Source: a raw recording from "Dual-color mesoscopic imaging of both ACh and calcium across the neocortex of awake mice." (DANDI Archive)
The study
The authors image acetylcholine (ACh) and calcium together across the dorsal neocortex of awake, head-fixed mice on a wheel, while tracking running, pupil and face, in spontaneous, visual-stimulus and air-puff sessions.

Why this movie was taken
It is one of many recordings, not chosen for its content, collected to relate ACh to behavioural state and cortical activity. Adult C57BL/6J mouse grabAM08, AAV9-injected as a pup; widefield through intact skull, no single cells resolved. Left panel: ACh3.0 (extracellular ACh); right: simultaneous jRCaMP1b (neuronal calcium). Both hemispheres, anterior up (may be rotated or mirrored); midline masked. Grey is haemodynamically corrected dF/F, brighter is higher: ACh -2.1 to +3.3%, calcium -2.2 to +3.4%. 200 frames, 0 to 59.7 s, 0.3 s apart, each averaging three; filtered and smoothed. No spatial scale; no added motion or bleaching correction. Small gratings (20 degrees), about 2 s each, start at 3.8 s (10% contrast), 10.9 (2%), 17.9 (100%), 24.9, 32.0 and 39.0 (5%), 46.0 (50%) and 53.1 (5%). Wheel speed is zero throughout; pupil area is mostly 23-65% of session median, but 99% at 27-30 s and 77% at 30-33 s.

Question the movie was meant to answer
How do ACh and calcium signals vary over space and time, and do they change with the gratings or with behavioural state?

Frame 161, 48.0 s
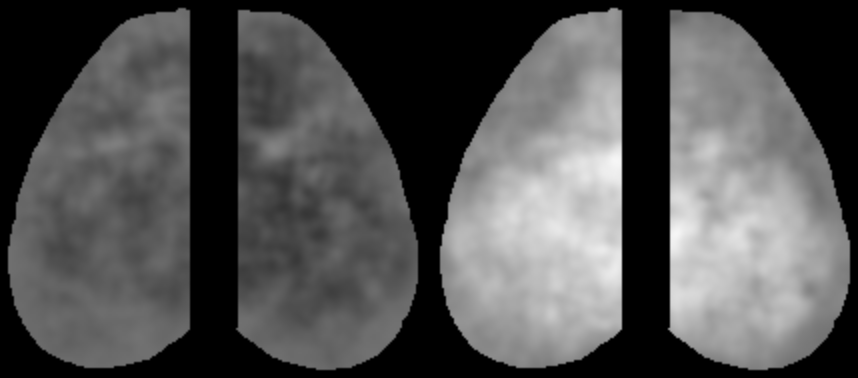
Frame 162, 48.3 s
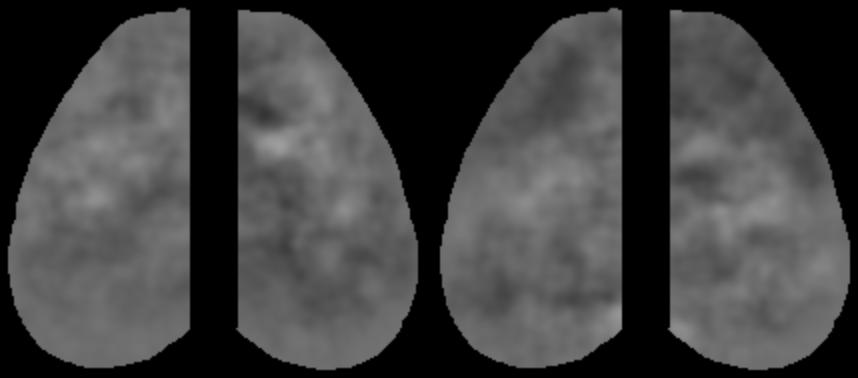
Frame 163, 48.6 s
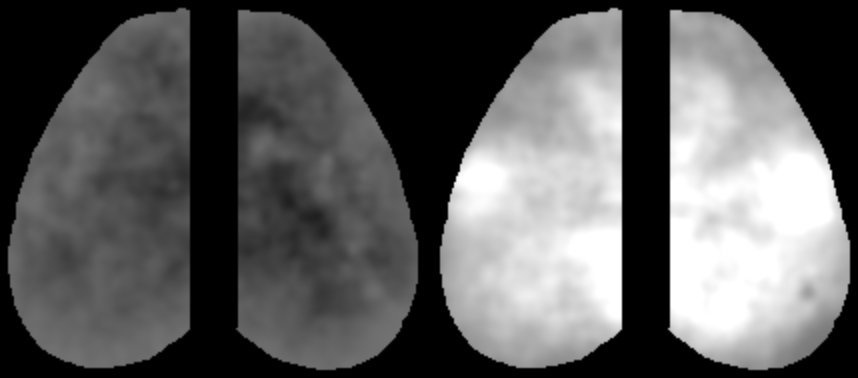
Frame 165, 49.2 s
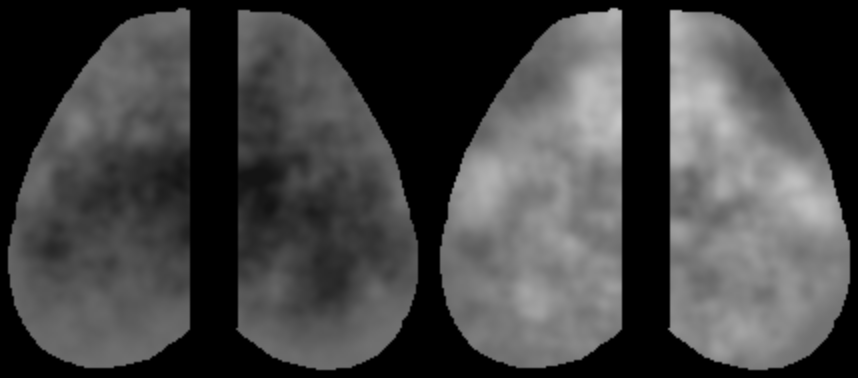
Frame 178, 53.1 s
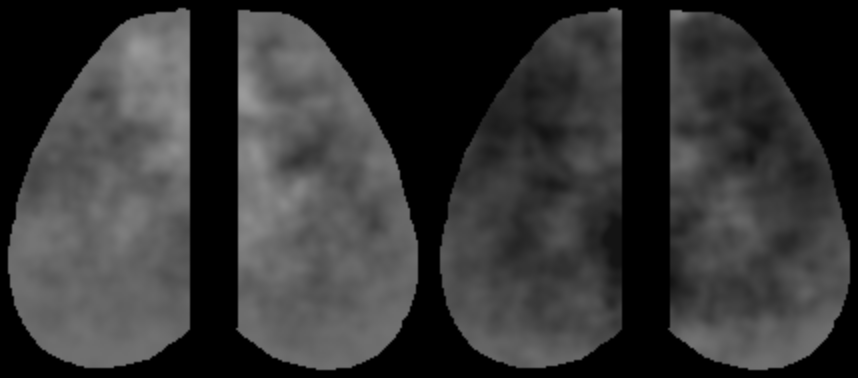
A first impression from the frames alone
Calcium alternates between near-baseline and strongly high in consecutive 0.3 s samples, so the true rhythm may be faster than the movie can show. Calcium is modest at 47.7 s, broadly high at 48.0 s, near baseline at 48.3 s and at the display ceiling at 48.6 s; 15.0-15.3 s shows a similar one-sample collapse. ACh makes small opposite steps each time. High-low-high in neighbouring samples is at the sampling limit, so a delta or 3-5 Hz type network oscillation could be aliased and blunted by the three-frame averaging. The notes treat these as pulses 0.5-1 s apart. The fall is also faster than expected for jRCaMP1b, so either a real fast rhythm is underestimated or a motion or correction artefact is mixed in. Either outcome changes how the pulses are read.

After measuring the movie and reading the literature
Still mouse's cortex flickers near sampling limit
In one still mouse with small pupils, calcium over most of the upper cortex rose, fell and rose again within about one second, quicker than this movie can follow well; irregular slow-wave-like pulses explain it better than a hidden 3-5 Hz rhythm, but no brain-wave recording was available to test that.

First, what is missing: the unaveraged frames, raw reference channel and LFP that would settle the question are not available, so cause and mechanism are untested.

The high-low-high sequence is real. Averaged over both hemispheres, calcium goes 0.24, 1.31, -0.29, 2.32, 0.86% in frames 160-164. Every calcium pixel dips at frame 162 and the hemispheres move together. It is one of 4 dips of at least 1% in 200 frames, in a trace whose autocorrelation over one 0.3 s step is only 0.35. The caution that the movie under-samples these pulses is justified.

The proposed hidden 3-5 Hz rhythm is poorly supported. Three-frame averaging suppresses those frequencies, so the alternation would need raw swings of about 3-8%. No spectral peak stands out, though the same test recovers injected 1.2 and 2 Hz tones. It cannot see 3 Hz even at 3%, so there the exclusion rests on amplitude. A brief 1.7-2.5 Hz burst remains possible.

The signal looks cortical rather than instrumental: fast changes split into medial/posterior and frontolateral patterns. Similar patterns occur in aroused movies and other mice, so they are general cortical modes, not a mark of this state. Fast activity is stronger at small pupil in 2 of 3 movies of this mouse, and in the main movie this survives removal of the event itself. Across all movies only 3 of 6 show a negative relation, and AM05 at fairly small pupil is quiet. Large dips occur in 2 of 6 movies, both from 1 of 3 mice. The claim covers that mouse only.

Irregular slow-wave-like pulses fit best (about 60%). Calcium delta waves that vanish on waking are published, in anaesthetised mice, and low arousal goes with delta synchrony. Drowsiness here is inference.

Part of the reader's worry survives. jRCaMP1b half-decay after visual stimuli is 0.5 s. The falls need a time constant below 0.4 s if true baseline is 1% beneath the lowest value seen, and the autocorrelation is lower than random drive through such an indicator would give. A low baseline, faster small-signal decay, or a vascular or correction error could explain it.

The opposite ACh steps hold at these frames but at only 12 of 17 dips (p = 0.14). A weak positive ACh relation 0.3 s after calcium is above chance in this movie; the same mouse's puff movie shows it in the same frame instead.

I rate this a sound sampling caution about a known kind of activity; the source paper could not be read.

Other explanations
1. Hidden 3-5 Hz rhythm, aliased: about 8%. Test that cannot be run: unaveraged frames. The average passes only 0.13 at 3 Hz, 0.21 at 4 Hz and 0.33 at 5 Hz; the 1.05% alternation would need raw swings of about +/-8, 5 and 3%, before indicator low-pass. No aliased peak, but injected 3 Hz at 3% also gave none, so 3-3.5 Hz is excluded only by amplitude. At 4.9 Hz 0.8% was detected.
2. Regular 1.7-2.5 Hz delta: about 15%, chiefly as a brief burst; needs +/-1.6-3.2%. A sustained 2 Hz, 0.8% tone would have been detected (0.4% would not); pulse-interval CV 0.44 lies within the AR(1) null 0.36-0.59, so pulses are neither more nor less regular than noise of that spectrum.
3. Correction, cardiac or respiratory aliasing, or motion: about 17% as main cause. For: falls and lag-1 faster than expected for jRCaMP1b; 10 Hz acquisition close to mouse heart rate (established knowledge); no reference channel. Against: area-structured modes, difference within a mouse, no same-sign step in ACh at 161-163, no spectral peak. A fixed dark spot moves at most about 3 displayed px in four bright calcium frames, a crude motion check.
4. Grating response: unlikely. Fast SD 0.43 during gratings and 0.72 in the 2 s afterwards, neither unusual under shifts (p 0.13, 0.09). Frame 161 coincides with the 50% grating's end, so an offset contribution to one pulse is not excluded.

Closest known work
Nearest opened: PMC5648115 (passages), transcranial GCaMP6 in mice at 16.8 Hz. Same: whole-cortex calcium delta (0.4-4 Hz), anterior-posterior structure, loss as the animal wakes. Differs: 1.5 Hz peak under ketamine/xylazine, absent awake; no ACh or pupil. It also reports small 3-5 and 8-10 Hz calcium peaks and attributes them to possible aliasing, respiration or heart rate, the artefact rival here. Left as new: only the small-pupil, unanaesthetised instance with simultaneous ACh, in 2 movies of 1 mouse.
PMC13645642 (passages opened): delta-band LFP synchrony goes with pupil constriction and stillness. Same state link; different measurement.
PMC12894671 (passages opened): widefield voltage imaging of 5 Hz bouts in V1, elsewhere only in retrosplenial cortex; differs from the broad events here.
PMC4846379 (passages opened): jRCaMP1b half-decay 500 +/- 45 ms after stimulus end in V1.
PMC8018737 (abstract only): familiar stimuli induce 5 Hz oscillations in V1.
PMC5883328 (passages opened): arousal effects by area in voltage imaging; no such alternation in passages read.

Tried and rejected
Lamp flicker: rejected by spatial modes and area differences. Pixel noise: rejected by left-right correlation 0.96. Spliced or repeated frames: none. Display saturation as cause: only frame 163 clips. Sustained rhythm: no peak, while controls at 1.2 Hz (0.4%) and 2 Hz (0.8%) were recovered. Stimulus locking: not significant. ACh as a fixed mirror image: 12 of 17 dips, p = 0.14. Two-mode structure as a low-arousal signature: dropped, because it recurs in aroused movies. Pupil relation as a general rule: dropped, 3 of 6 movies negative.
Could processing have made it? Averaging three frames only attenuates a Nyquist alternation of slow signals, but it can fold faster (>1.67 Hz) activity into it. Median filter and smoothing are spatial only. Selecting the excerpt and event favours an extreme. Upstream haemodynamic correction could contribute and is untested. Not possible here: unaveraged frames, raw channels, frame shifts (fixed mask, dF/F only), LFP, face motion.

